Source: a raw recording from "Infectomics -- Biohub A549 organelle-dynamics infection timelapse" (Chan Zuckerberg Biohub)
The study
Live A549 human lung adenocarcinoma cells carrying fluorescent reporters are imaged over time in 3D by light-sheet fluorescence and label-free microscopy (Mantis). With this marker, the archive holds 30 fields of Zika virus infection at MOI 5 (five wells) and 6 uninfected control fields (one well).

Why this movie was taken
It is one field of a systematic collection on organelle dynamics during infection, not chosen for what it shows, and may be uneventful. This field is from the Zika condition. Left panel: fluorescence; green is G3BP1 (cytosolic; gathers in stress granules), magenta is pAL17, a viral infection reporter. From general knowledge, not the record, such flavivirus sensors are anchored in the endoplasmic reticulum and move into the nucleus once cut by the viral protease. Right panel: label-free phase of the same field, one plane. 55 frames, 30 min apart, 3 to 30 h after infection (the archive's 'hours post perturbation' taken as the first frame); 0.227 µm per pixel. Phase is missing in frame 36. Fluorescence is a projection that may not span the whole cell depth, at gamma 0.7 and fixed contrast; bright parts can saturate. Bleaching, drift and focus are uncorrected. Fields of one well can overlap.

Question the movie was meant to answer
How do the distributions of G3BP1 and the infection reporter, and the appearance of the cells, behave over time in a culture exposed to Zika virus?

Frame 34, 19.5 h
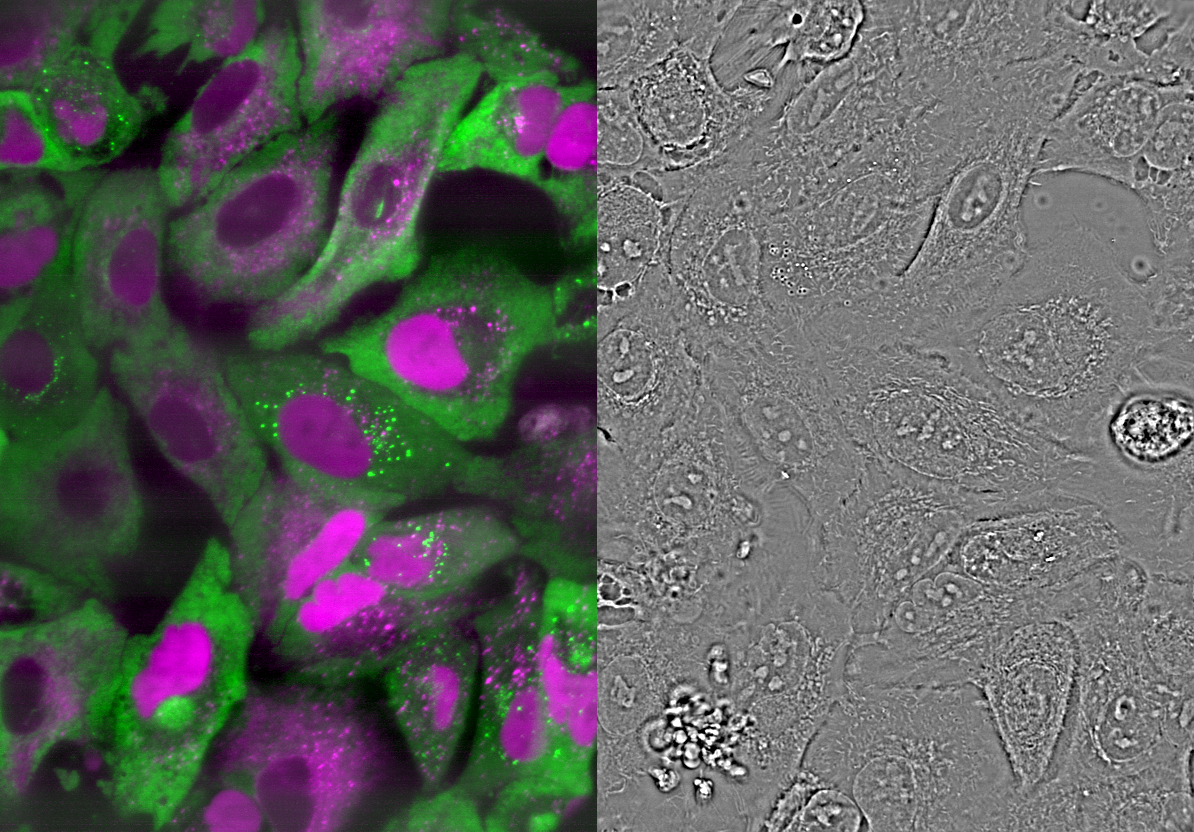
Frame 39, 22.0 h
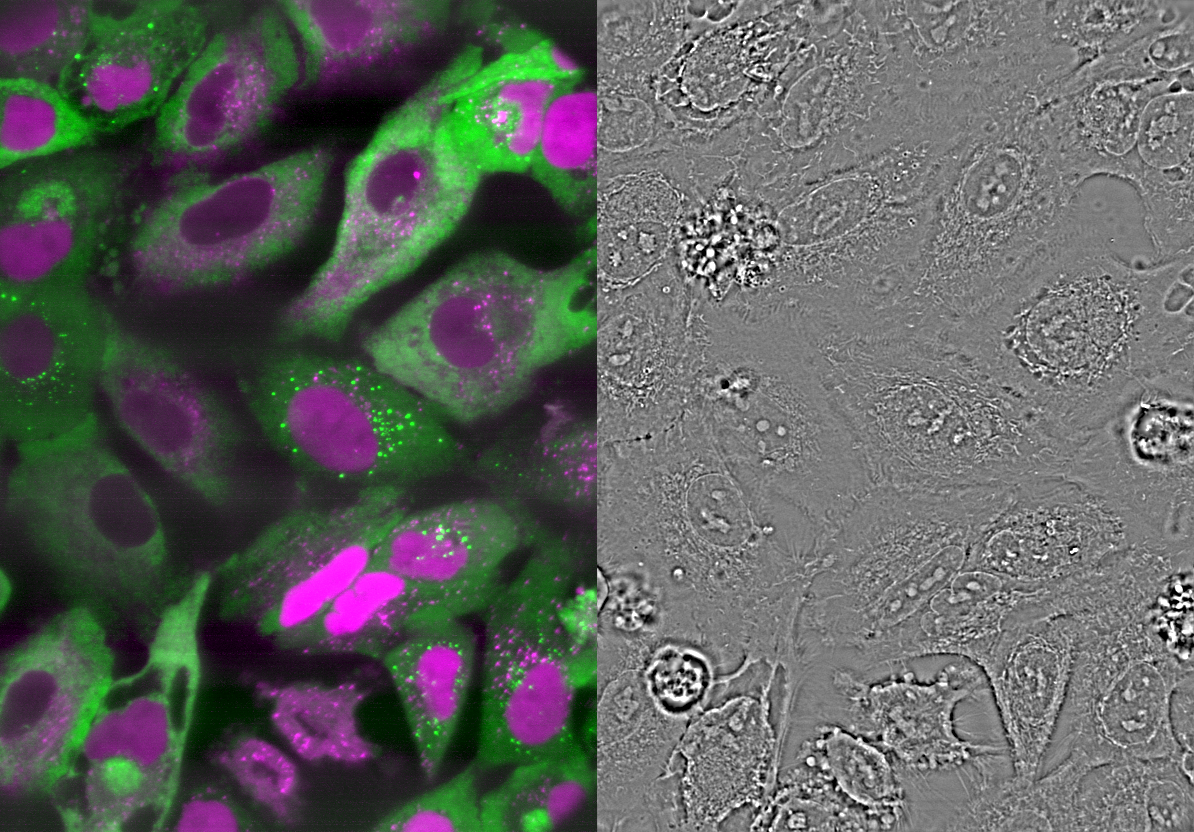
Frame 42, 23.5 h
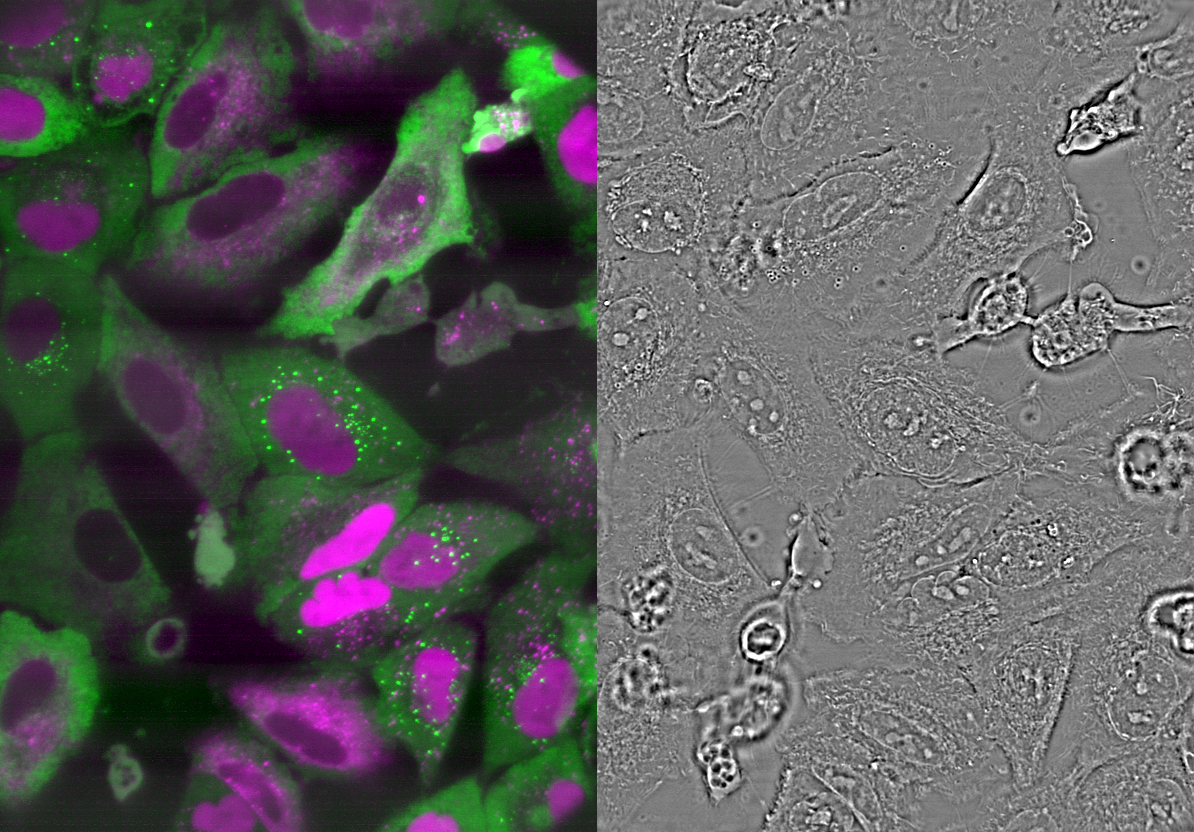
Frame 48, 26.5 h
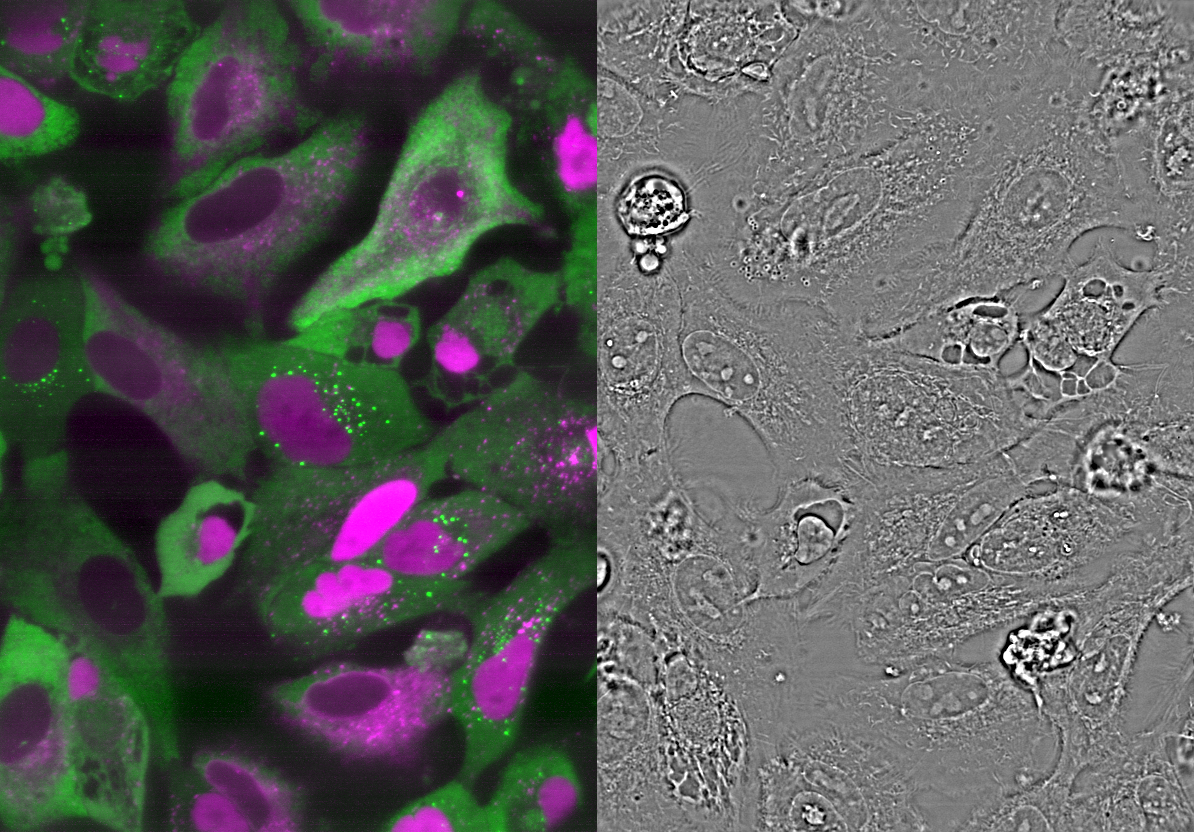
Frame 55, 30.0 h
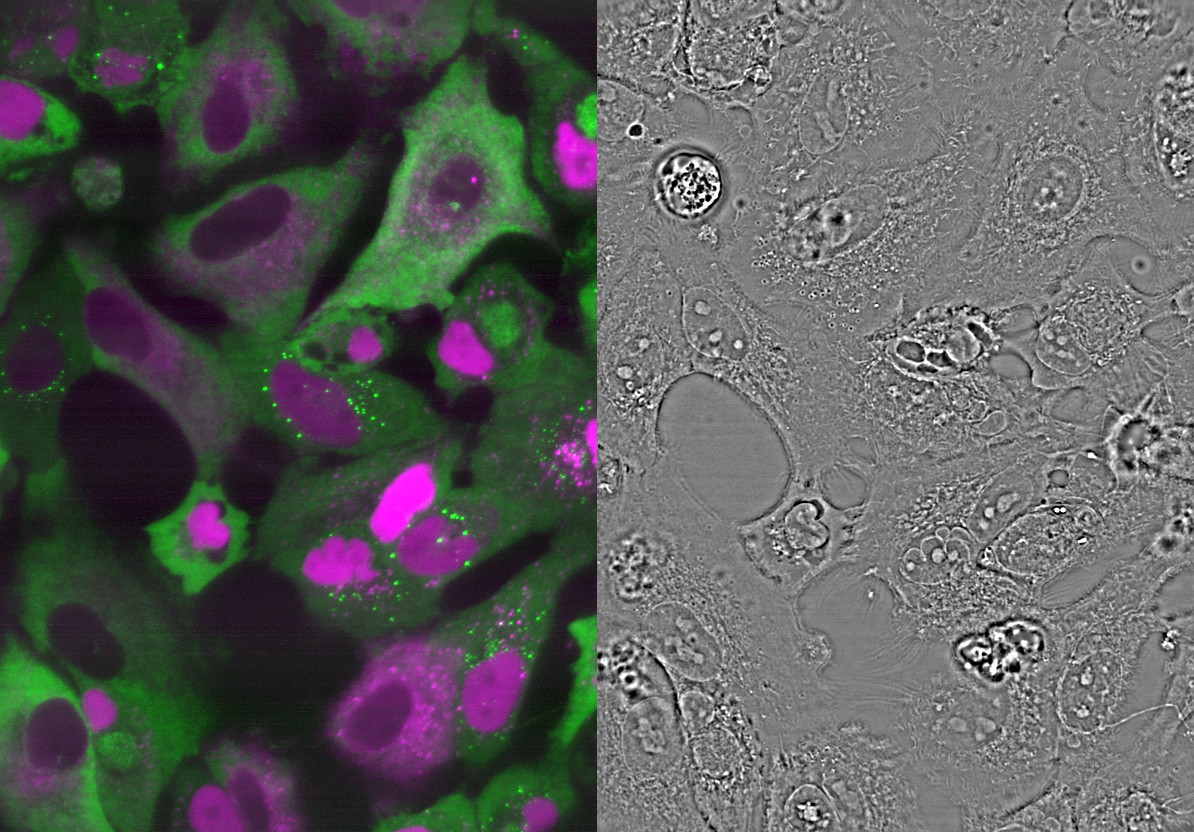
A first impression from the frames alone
Daughters of reporter-positive mothers keep small, compact nuclei and spread poorly for hours. Seen in the frames: after division at about 23-23.5 h, the daughters in both lineages keep compact nuclei, much smaller than the mother's, through 30 h, in small vacuolated cells. By contrast, daughters of the reporter-dim cell that divided below the cluster at about 22 h are spread with broad nuclei by about 23.5 h. Established: nuclei normally re-expand in early G1 through nuclear import and membrane supply from the ER. Inference: infection may allow mitosis but impair nuclear regrowth, perhaps because ER membrane is diverted to replication or vacuoles, or because translation is reduced. Poor spreading and crowding by vacuoles are simpler alternatives.

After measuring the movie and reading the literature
Late Zika-infected cells divide into small-nucleus daughters
When five cells with advanced Zika infection divided, nine of their ten daughters had nuclei that looked about half the usual area for hours, but flat images cannot tell whether those nuclei were really smaller or just rounder.

The decisive test, nuclear volume in 3D, cannot be run on these projections, so this report concerns projected area.

Five cells that divided with the protease reporter already in the nucleus gave ten measurable daughters; nine had nuclei of 34-75 µm² at 2.5-6.5 h and one was ordinary at 114. A sixth such mother, in C5, gave crowded nuclei that could not be measured cleanly. In the main movie the four daughters measured 57, 75, 58 and 46 µm², from mothers of 228 and 212. Seven uninfected daughters from one field measured 109-152.

Late timing was checked directly. Reporter-dim cells dividing at frames 32-47 in the infected wells gave seven daughters of 98-143 µm² with adequate frames; one single-frame value, 77, comes close to the positive class. A pair born at frame 17 turned positive later with ordinary nuclei. The association is therefore with the mother's state at division in the cells counted, not with late hours alone. Infection stage itself was not manipulated.

The first reader overstated two points. One of four main-movie nuclei regrew to 98 µm² by 30 h, and at least two of the four cells had wide footprints, at least 463 and 534 µm² against 491-570 in controls.

Positive mothers also divided slowly: 3-4 frames between nuclear breakdown and two cells, against 1-2 in ten uninfected and eleven dim divisions, scored by eye.

The cause is not shown. Projection could have produced much of the result: a 60 µm² sphere has the volume of a 117 µm² nucleus 4.5 µm tall, and B6 daughters with small nuclei were small cells. One tapered daughter grew as its vacuoles cleared. Rounding fails as the full account only in two spread cells. Nuclear reporter returned to the mother's level in one tapered daughter but not in its sister, so import recovers at least partly. Different masks for bright and dark nuclei may add some difference. Faulty chromosome segregation is possible; DNA is unlabelled.

The nearest opened paper, PMC5180086, reports mitotic defects and progeny death in Zika-exposed neural progenitors. PMC9093132 reports mitotic catastrophe. Published pore and ER work makes a growth defect plausible but was not tested here. The record mentions no such finding, and limited open-access searches found no report of daughter nuclear area by infection state. What is left as new is a small, repeatable description whose mechanism is open.

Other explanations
1. Rounder, taller nuclei of near-normal volume in small or vacuole-crowded cells (about 45% as main cause). For: B6 footprints 146-210 µm² with nucleus/cell 0.29-0.48 against 0.19-0.24 in controls; tapered-right grew as its vacuoles cleared. A 60 µm² sphere holds about 350 µm³, the same as a 117 µm² ellipsoid 4.5 µm tall (arithmetic). Against: 2 cells with wide footprints had nuclei of 58 and 46; fresh control daughters are already near 100.
2. True growth deficit through ER membrane, pores or translation (about 25%). For: those same two spread cells only, and one of them later regrew. Against simple import failure: nuclear-centre reporter rose from 0.25 to 0.75 in tapered-right, matching the mother (0.64-0.81), and reached 0.88 in B6_2b. In tapered-left it reached only 0.57, below the mother, so full import recovery is not general.
3. Faulty mitosis, DNA damage or chromosome loss (about 20%). For: 1.5-2 h mitoses; some daughters die (B5 frame 34; B6 about frames 43-50). Against: two-way divisions and no obvious micronuclei, but DNA is unlabelled.
4. Early pyknosis (about 5%): all four main-movie daughters lived at least 6.5 h.
5. Mask, saturation or display artefact (about 5%): thresholds and phase argue against it. Bright nuclei would, if anything, look larger from saturation. Different masks (bright reporter versus dark-in-green) were used for the two classes, so part of the gap could be method.
6. Phototoxicity or late timing alone: disfavoured by checks.

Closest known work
Nearest: PMC5180086 (passages opened): live imaging of Zika-exposed neural progenitors with labelled histone; lagging chromosomes, micronuclei, multipolar spindles, progeny death. Same: infection disturbs division and progeny. Left as new: post-mitotic nuclear area followed over hours in A549 by reporter state of the mother.
PMC9093132 (passages opened): mitotic catastrophe in infected neural progenitors, milder in other cells; no regrowth measurement in the passages read.
PMC5850402 (passages opened): cleavable nuclear reporter in Zika-infected A549 followed live to death; suggests studying mitosis with it; daughters not described in passages read.
PMC7354628 (passages opened): Zika alters TPR, Nup153 and Nup98; mentions kidney-shaped nuclei. Possible mechanism only.
PMC13180977 (passages opened): ER-held pore assemblies support nuclear expansion in G1; no virus in passages read.
PMC10620154 (abstract only): light can prolong mitosis; a caution.

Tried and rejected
Leaking tracks (S_up at first, late B6_1b, K3, K5b) were excluded by solidity, window-contact and size limits or re-cut. Inverted-magenta masks under-segment dim nuclei. C5 positive daughters could not be separated and were not pooled. Dim-daughter tracks in a check lost many frames to the same limits; single-frame values are reported but not relied on. Volume was not attempted beyond a bound. The earlier statement that reporter regains the mother's level was narrowed: true in tapered-right, not in tapered-left. Apparent inheritance of the G3BP1 body by one daughter was not measured. Seeds, footprints and timing are manual and unblinded. A folder for an unopened movie was present and left unused, the five-movie limit being reached.

